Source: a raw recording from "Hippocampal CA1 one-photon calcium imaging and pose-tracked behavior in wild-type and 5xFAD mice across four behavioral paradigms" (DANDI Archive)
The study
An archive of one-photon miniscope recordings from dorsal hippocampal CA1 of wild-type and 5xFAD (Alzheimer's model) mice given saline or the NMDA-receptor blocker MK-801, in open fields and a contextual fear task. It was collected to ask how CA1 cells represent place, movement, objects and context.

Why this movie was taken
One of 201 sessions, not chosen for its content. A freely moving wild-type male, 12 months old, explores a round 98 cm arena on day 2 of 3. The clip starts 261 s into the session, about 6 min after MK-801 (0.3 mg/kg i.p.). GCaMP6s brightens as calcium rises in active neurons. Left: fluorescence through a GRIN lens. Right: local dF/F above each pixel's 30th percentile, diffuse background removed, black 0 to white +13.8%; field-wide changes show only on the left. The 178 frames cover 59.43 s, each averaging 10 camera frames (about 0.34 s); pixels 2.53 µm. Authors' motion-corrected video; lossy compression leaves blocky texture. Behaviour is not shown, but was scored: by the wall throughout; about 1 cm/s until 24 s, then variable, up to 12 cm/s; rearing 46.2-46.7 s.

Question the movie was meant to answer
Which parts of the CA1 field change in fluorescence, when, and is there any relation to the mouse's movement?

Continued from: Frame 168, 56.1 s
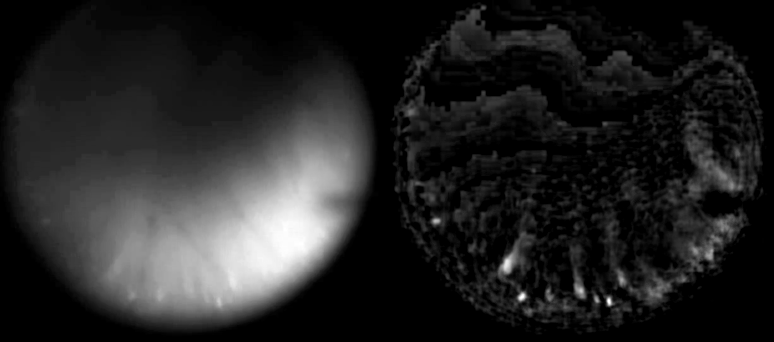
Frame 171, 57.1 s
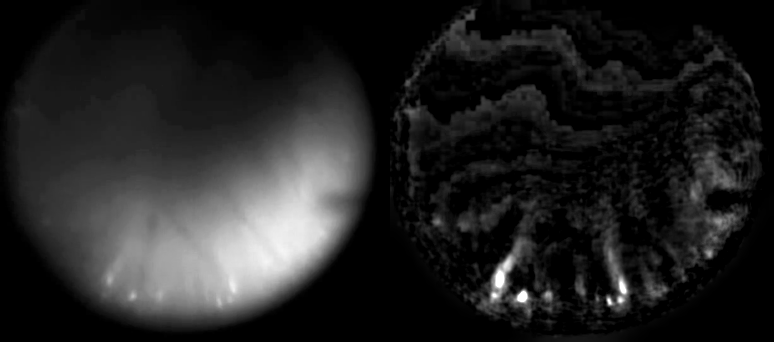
CA1 firing intensifies at two separate sites along the arc while neighbours between them wind down. In the radial process beyond the compact neuron, the strongest calcium shifts toward the cell-body arc: the shaft segment bright at 56.1-56.4 s is joined by brighter spots nearer the arc by 56.7 s, and one of these dominates at 57.1 s. A single back-propagating spike would cross this distance in milliseconds, so a shift over most of a second more likely reflects repeated bursts building calcium near the soma, or overlapping cells recruited in turn. The compact neuron strengthens from 56.7 s, suggesting renewed firing.

On the dominant neuron's far-end side, the previously faint streak and its base brighten together by 57.1 s, consistent with spikes invading the apical dendrite. The tailed cell loses its streak and fades, and the dominant neuron itself weakens.

Raw fluorescence falls across the bright tissue even as these cells stand out in it, so the field-wide signal again separates from local bursts.

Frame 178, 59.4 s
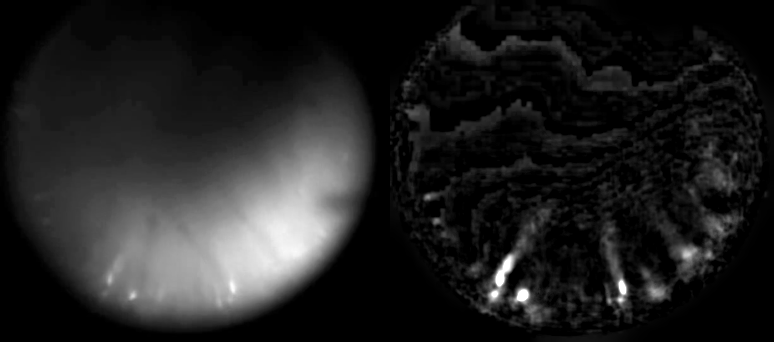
CA1 keeps firing at the two sites that intensified by 57.1 s and recruits further cells toward the far end. The neuron with the streak beside the old dominant cell loses most of its dendritic signal by 58.1 s and regains it by 59.1 s, while its soma never goes dark. This rebound suggests a second burst invading the apical dendrite, where calcium clears faster than in the soma. The process beyond the compact neuron extends inward by 57.8-58.8 s and then dims from its inner end; its bright arc-side spots persist, so repeated bursts remain likely.

Toward the far end, a hazy source strengthens, and beyond it an inward plume appears by 58.4 s, then fades as its arc-side end brightens. The old dominant neuron is nearly silent by 59.4 s. Raw fluorescence falls from about 22% to 17% after 58.4 s, as the mouse slows to about 2 cm/s, while these cells stay bright.

Across the clip the field-wide signal broadly follows running speed, rising with running after 24, 38 and 52 s and falling when the mouse slows, with the 44-46 s run as an exception. Local bursts do not follow it closely, and no single cell's activity can be tied to a particular movement.

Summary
CA1 pyramidal neurons integrate hippocampal and entorhinal input under local inhibition. Their bursts admit calcium, which GCaMP6s reports in somata and probably apical dendrites. Here, activity passed among small groups of neurons along one arc, without a visible burst of the whole population. Three strong cells at 0 s gave way to others with staggered onsets through 16.8 s. After a lull near 20.5 s, one neuron dominated from 21.8 s.

From about 23.8 s, fluorescence rose across the field as the mouse began to run, while recruitment spread. Another neuron peaked near 31.6 s and then faded steadily, to half by about 39 s and near rest by 47 s. A neighbour nearer the far end, active from 42.6 s, then led, with its largest burst at 46.7-47.3 s. Processes about 150-200 µm long or more lit up near 34.2, 37.6, 41.0, 46.7 and 55.1 s. A mainly hazy phase around 51 s preceded renewed firing from 54 s, still strong at 59.4 s. Without a saline comparison, MK-801's contribution cannot be isolated.

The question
Clear cellular changes lie along the bright arc, with radial processes reaching inward; the dark interior brightens with the whole field but shows no cells, perhaps because expression or focus is poor. Cells change throughout, as 0.0, 26.2, 37.9, 47.3 and 59.4 s show. The faint far-end patch of the first 23 s is probably a background-subtraction residue over a dark shadow.

The field-wide signal is related to movement. It rises by about 20% with the first run (24-34 s), falls with slowing, rises again to peaks near 40.6 and 56.4 s around runs at 6-8 cm/s, and sinks at 52.4 s and after 58.4 s when the mouse is slow. Over 2 s means its rank correlation with speed is 0.90, or 0.70 after 24 s alone. The 11 cm/s run at 44-46 s brings no rise, and some steps (37.6, 43.0 s) occur at low mean speed. Such slow signals correlate easily, and this is one animal and one minute; another recording from this mouse gives 0.51 with its body-motion index. Sideways image motion stays under 1 µm, but blood volume, focus depth or arousal could contribute as well as calcium.

Individual cells follow speed less. Turnover before 24 s, at about 1 cm/s, shows that firing does not require running, and after 24 s the active area tracks speed only weakly (0.34). Rearing (46.2-46.7 s) overlaps a dendrite-like signal, and one neuron's steep rise follows as it ends, without a field-wide surge. No cell can be tied to a movement by eye.

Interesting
1. Several radial processes lose calcium faster at their inner ends (37.6-40, 46.3-48 and 55.1-56.1 s): in the clearest, the inner end halves in about 0.7 s and the arc side in 2.4 s. The 34.2 s process does not show it. Faster clearance in thin apical dendrites is probable, since cells overlap. Two-photon imaging of sparsely labelled neurons at higher speed could test it.

2. One neuron took roughly 15 s to fade (31.6 to about 47 s). Tapering firing or slow clearance could explain it, and MK-801 need not: signals taking over 5 s to halve also occur in a saline-treated mouse and in this mouse on a day without injection. Electrophysiology with imaging, and the same animal under saline in the same arena, would separate these.

3. Some sites light up again after long gaps: one fires at 7.1, 21.8 and 57 s, and one lit at 0 s matches the compact neuron at 59.4 s. Their positions agree to about 3 µm. This could mean renewed place or head-direction drive. I am fairly sure of the site, less of cell identity. Source extraction with position tracking across the session would test both.

